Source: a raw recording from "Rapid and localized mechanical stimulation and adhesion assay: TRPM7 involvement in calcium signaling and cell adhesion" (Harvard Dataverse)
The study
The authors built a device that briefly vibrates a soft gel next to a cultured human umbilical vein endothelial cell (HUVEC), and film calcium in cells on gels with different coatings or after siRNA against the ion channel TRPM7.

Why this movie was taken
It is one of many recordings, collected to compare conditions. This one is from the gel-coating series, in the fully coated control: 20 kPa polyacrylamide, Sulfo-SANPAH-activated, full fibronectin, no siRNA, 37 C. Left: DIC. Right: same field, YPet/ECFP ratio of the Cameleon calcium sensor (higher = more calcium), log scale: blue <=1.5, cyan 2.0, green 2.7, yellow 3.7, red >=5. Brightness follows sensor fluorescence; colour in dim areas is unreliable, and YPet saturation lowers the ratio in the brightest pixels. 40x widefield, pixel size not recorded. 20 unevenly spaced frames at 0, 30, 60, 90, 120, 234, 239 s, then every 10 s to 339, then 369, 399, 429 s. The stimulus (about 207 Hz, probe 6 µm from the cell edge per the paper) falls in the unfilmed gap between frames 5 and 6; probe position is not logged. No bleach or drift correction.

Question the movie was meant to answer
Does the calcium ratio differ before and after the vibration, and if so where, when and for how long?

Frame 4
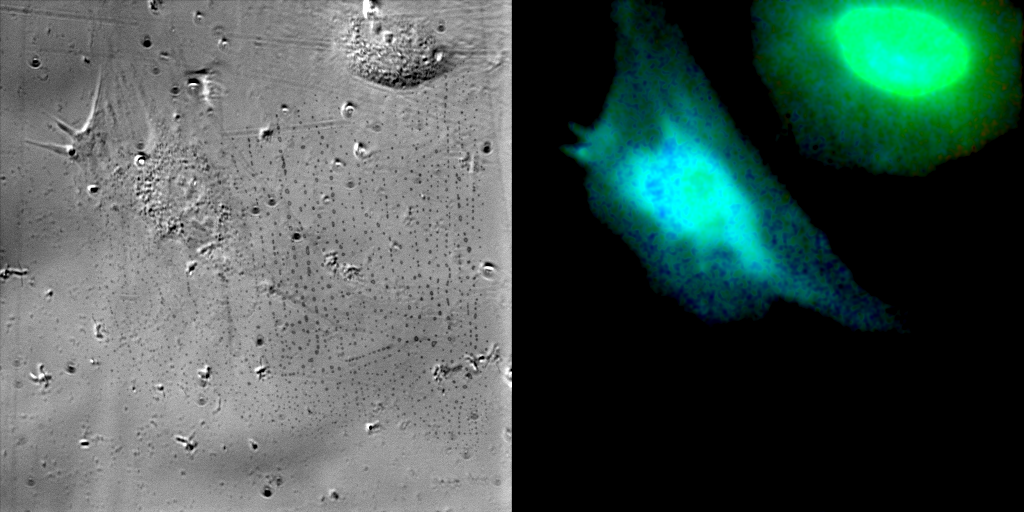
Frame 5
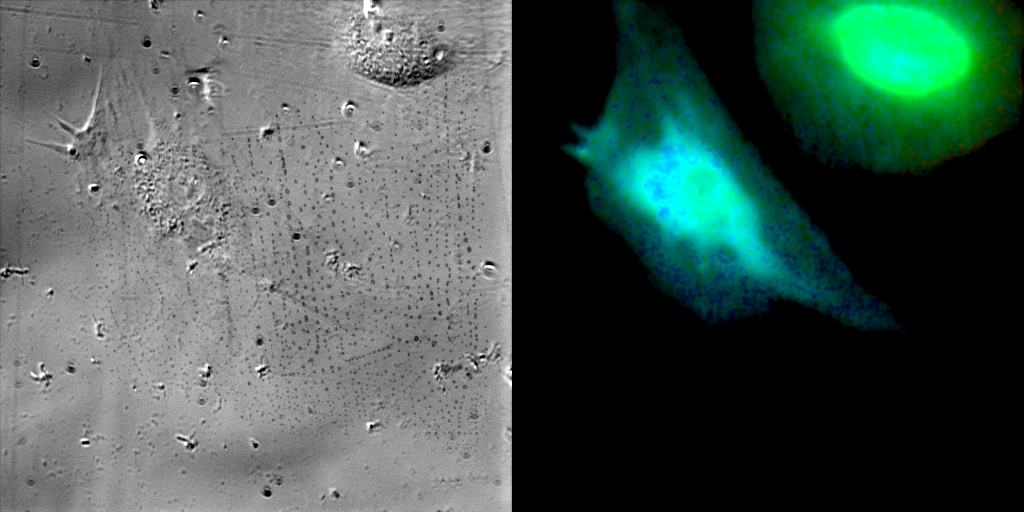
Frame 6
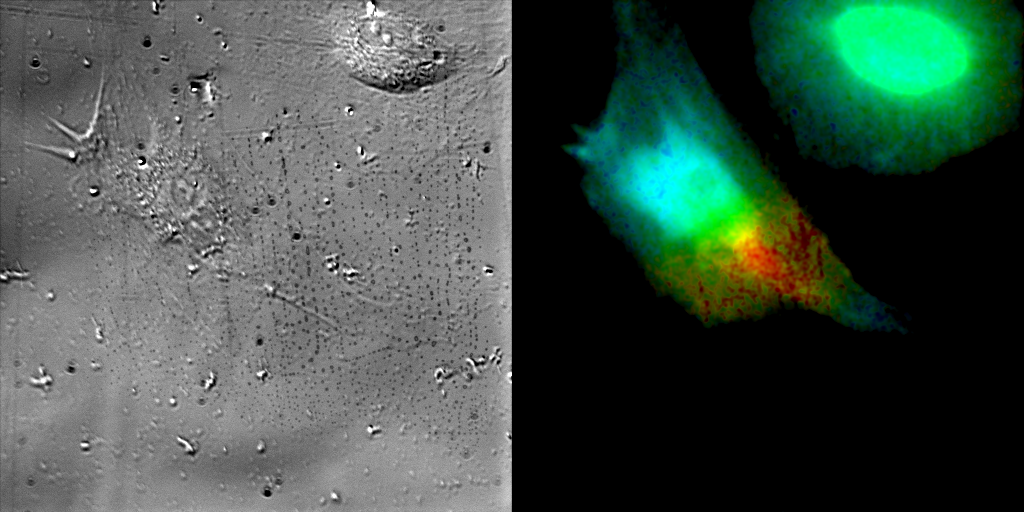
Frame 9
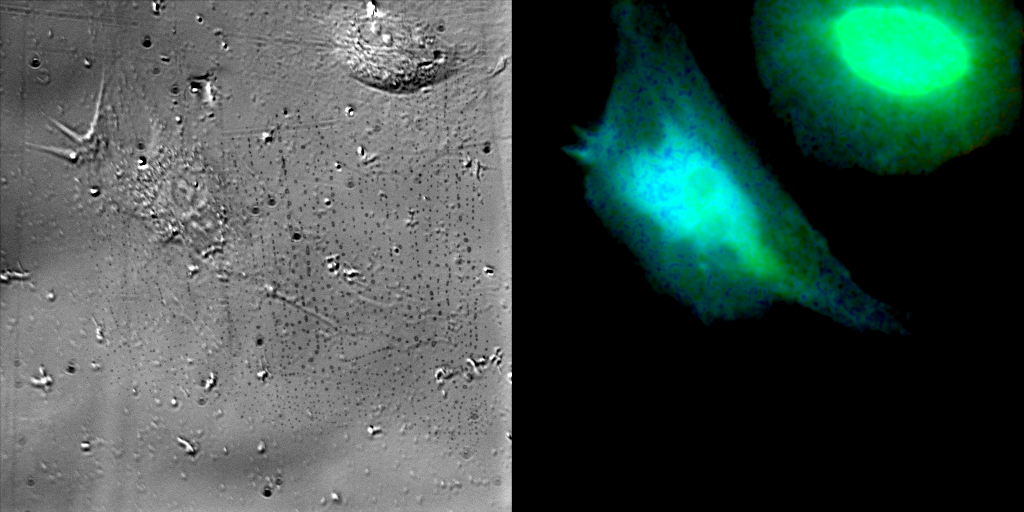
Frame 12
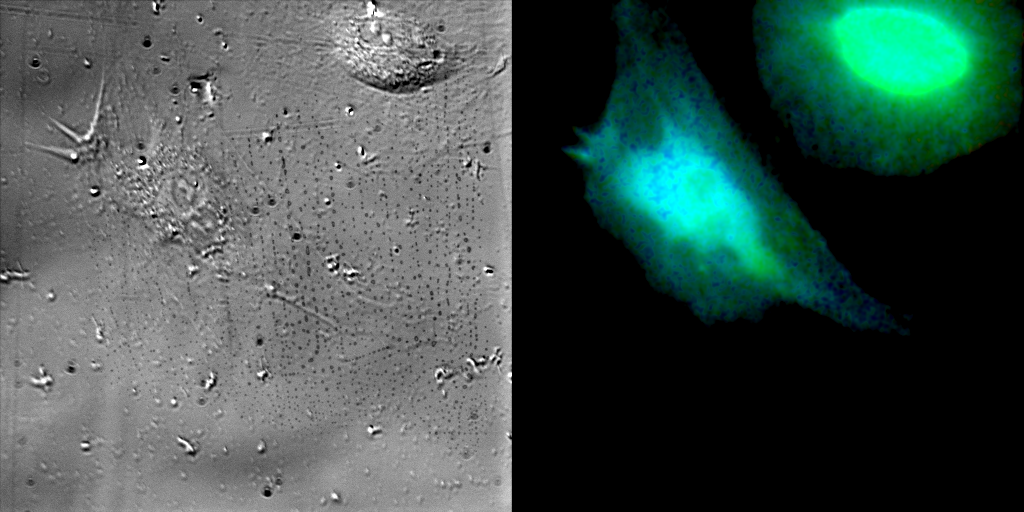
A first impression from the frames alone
Calcium stays in a band with nearly fixed borders, sparing the nuclear side and the extension's tip. Seen: in the first view after the vibration the ratio is about 4.5 at the core of a band running margin to margin across the extension's base. The nuclear region and the tip stay near 2. As the band fades, its borders barely move and neither spared region rises in turn. Known: buffers and pumps shorten calcium's reach, and ER-driven waves normally carry a signal onward. Inference: removal probably beats diffusion here, and the ER does not regenerate the signal. The spared tip is the odd part, because it is continuous with the hot base and ordinary thin cytoplasm. It may have fewer open channels, strong extrusion, or have been outside the strained gel. The source may also still have been active at 234 s by schedule, holding a steady gradient. Saturation could hide some rise in the bright body but not in the dim tip.

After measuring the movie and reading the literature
Local calcium rise shrinks inward, sparing cell tip
After a nearby vibration, calcium rose in one part of a blood-vessel cell and faded with its edges drawing inward; the cell's narrow tip stayed nearly at rest for a reason this movie cannot show.

Two tests came out against, or limited, the simple reading. A held-out fit failed to explain the spared tip by distance, and nothing in this movie tests channels, ER or strain.

What is seen: when filming resumes, calcium is high at the base of the tapering extension and near rest elsewhere. Median ratio peaks at 4.43 against about 2.0. Pixels as dim as the tip read 3.5-3.8 inside the band but 2.0 at the tip, and unsaturated pixels beside the nucleus rise little. The confinement is real.

The borders are not fixed. Half-maximum width falls from 130 to 82 px in 25 s. The nuclear border withdraws steadily; the tip border moves out by 5 px, then withdraws. The tip's shoulder rises slightly from 234 to 239 s while the core falls, a weak hint of spread.

That removal outpaces diffusion is supported as a limit. Diffusion with uniform removal fits best at 1-2 um2/s, and 20 um2/s costs 1.6-2.0 times the best error. Synthetic movies with 10 and 20 um2/s were recovered, so fast spread would have been detected, given the assumed pixel size, sensor curve and a stopped source. Values of 0 and 2 are hard to tell apart, and the model leaves error above noise. A residual to 339 s suggests a lingering source or slow recovery.

The tip remains odd. A spot fitted to the whole cell looks good (R2 0.90), but when the tip is held out, the best-fitting spots centred near the cell predict a rise of 1.4-2.5 there, against 0.16 seen. A centre inside the cell can predict it, with a poorer fit elsewhere. An isotropic spot is a crude stand-in for gel strain, and probe position is unlogged, so uneven strain or adhesion is as open as a special tip. This is one cell of six.

Confined responses occur in 3 of 6 movies including this one; one spreads then withdraws, one is global, one hardly responds. Contraction is clear in two of the three; the weak third widens slightly first.

The source paper says that most responses lie near the probe. The group's 2011 paper defines local responses with little distal rise in 20% of controls, and shows that emptying ER stores or blocking PLC makes them the majority. That makes absence of an ER relay likely here; an earlier, wider rise in the unfilmed gap is not excluded. What is left is a measured contraction and one unexplained spared tip.

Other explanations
1) Persisting source at 234 s: about 30% as contributor. For: residual to 339 s. Against as main account: core falls 2.30 to 0.71 in 15 s.
2) Sensor curve hides low tails, so narrowing is partly apparent: about 30%. Low D survives Hill slopes 1-2.7, but the true curve is unknown.
3) Tip simply outside a spot centred in the cell: about 25%. For: one centre gives +0.17. Against: worse fit; the paper puts the probe outside the cell.
4) Tip has fewer channels, strong extrusion or a diffusion barrier: about 20%. For: held-out tip far below prediction, seen in this cell only. Against strong extrusion: the tip shoulder did not fall faster than the core from frame 6 to 7.
5) An earlier wider or global rise had already retreated: about 20%, unfilmed; the 2011-04-30 cell spread and withdrew within seconds.
6) Dimness, saturation or motion artefact: under 5%.

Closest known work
PMC3203865 (opened), nearest: same group, HUVEC, Cameleon, vibrated gel. Local responses in 20% of controls with 'little or no response at the distal part'; thapsigargin, U73122, Gd3+ and ML-7 give mostly local responses. Same: confinement and likely cause. Differs: 140 Hz horizontal device, regional classes. Left as new: border contraction over 25 s, and a spared tip on the far side of the hot base in one cell.
PMC4422584 (opened): local response as typical for this device.
PMC11550887 (opened by keyword): buffers and apparent Ca2+ diffusion in general; not these numbers.
PMC6685976 (abstract only): spatially restricted Piezo1 flickers without external force.

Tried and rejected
My own first claim that distance from the centre explains the tip: rejected by hold-out. Tip dimness: rejected. YPet saturation hiding a nuclear-side rise: rejected in unsaturated pixels. Image shift: fluorescence edge moves at most 1 px from frame 5 in frames 6-9, although DIC moves 6-7 px; a check's DIC tracking was confounded in frames 18-20. Probe position: none seen in the DIC frames viewed. Baseline-difference areas for 2011-04-30 were unreliable in its near-black lobe, so absolute ratio was used.
Processing: prior smoothing (1.5 px) and my own smoothing and medians are far smaller than the 130-px band; they cannot make it or its contraction, but blur the borders by a few px. The display cap (13% of pixels in the peak bin) can flatten and so widen the frame 6 peak, adding to apparent narrowing; narrowing continues from frame 7 to 9. Widefield projection could mix cell thickness into the ratio, not tested.

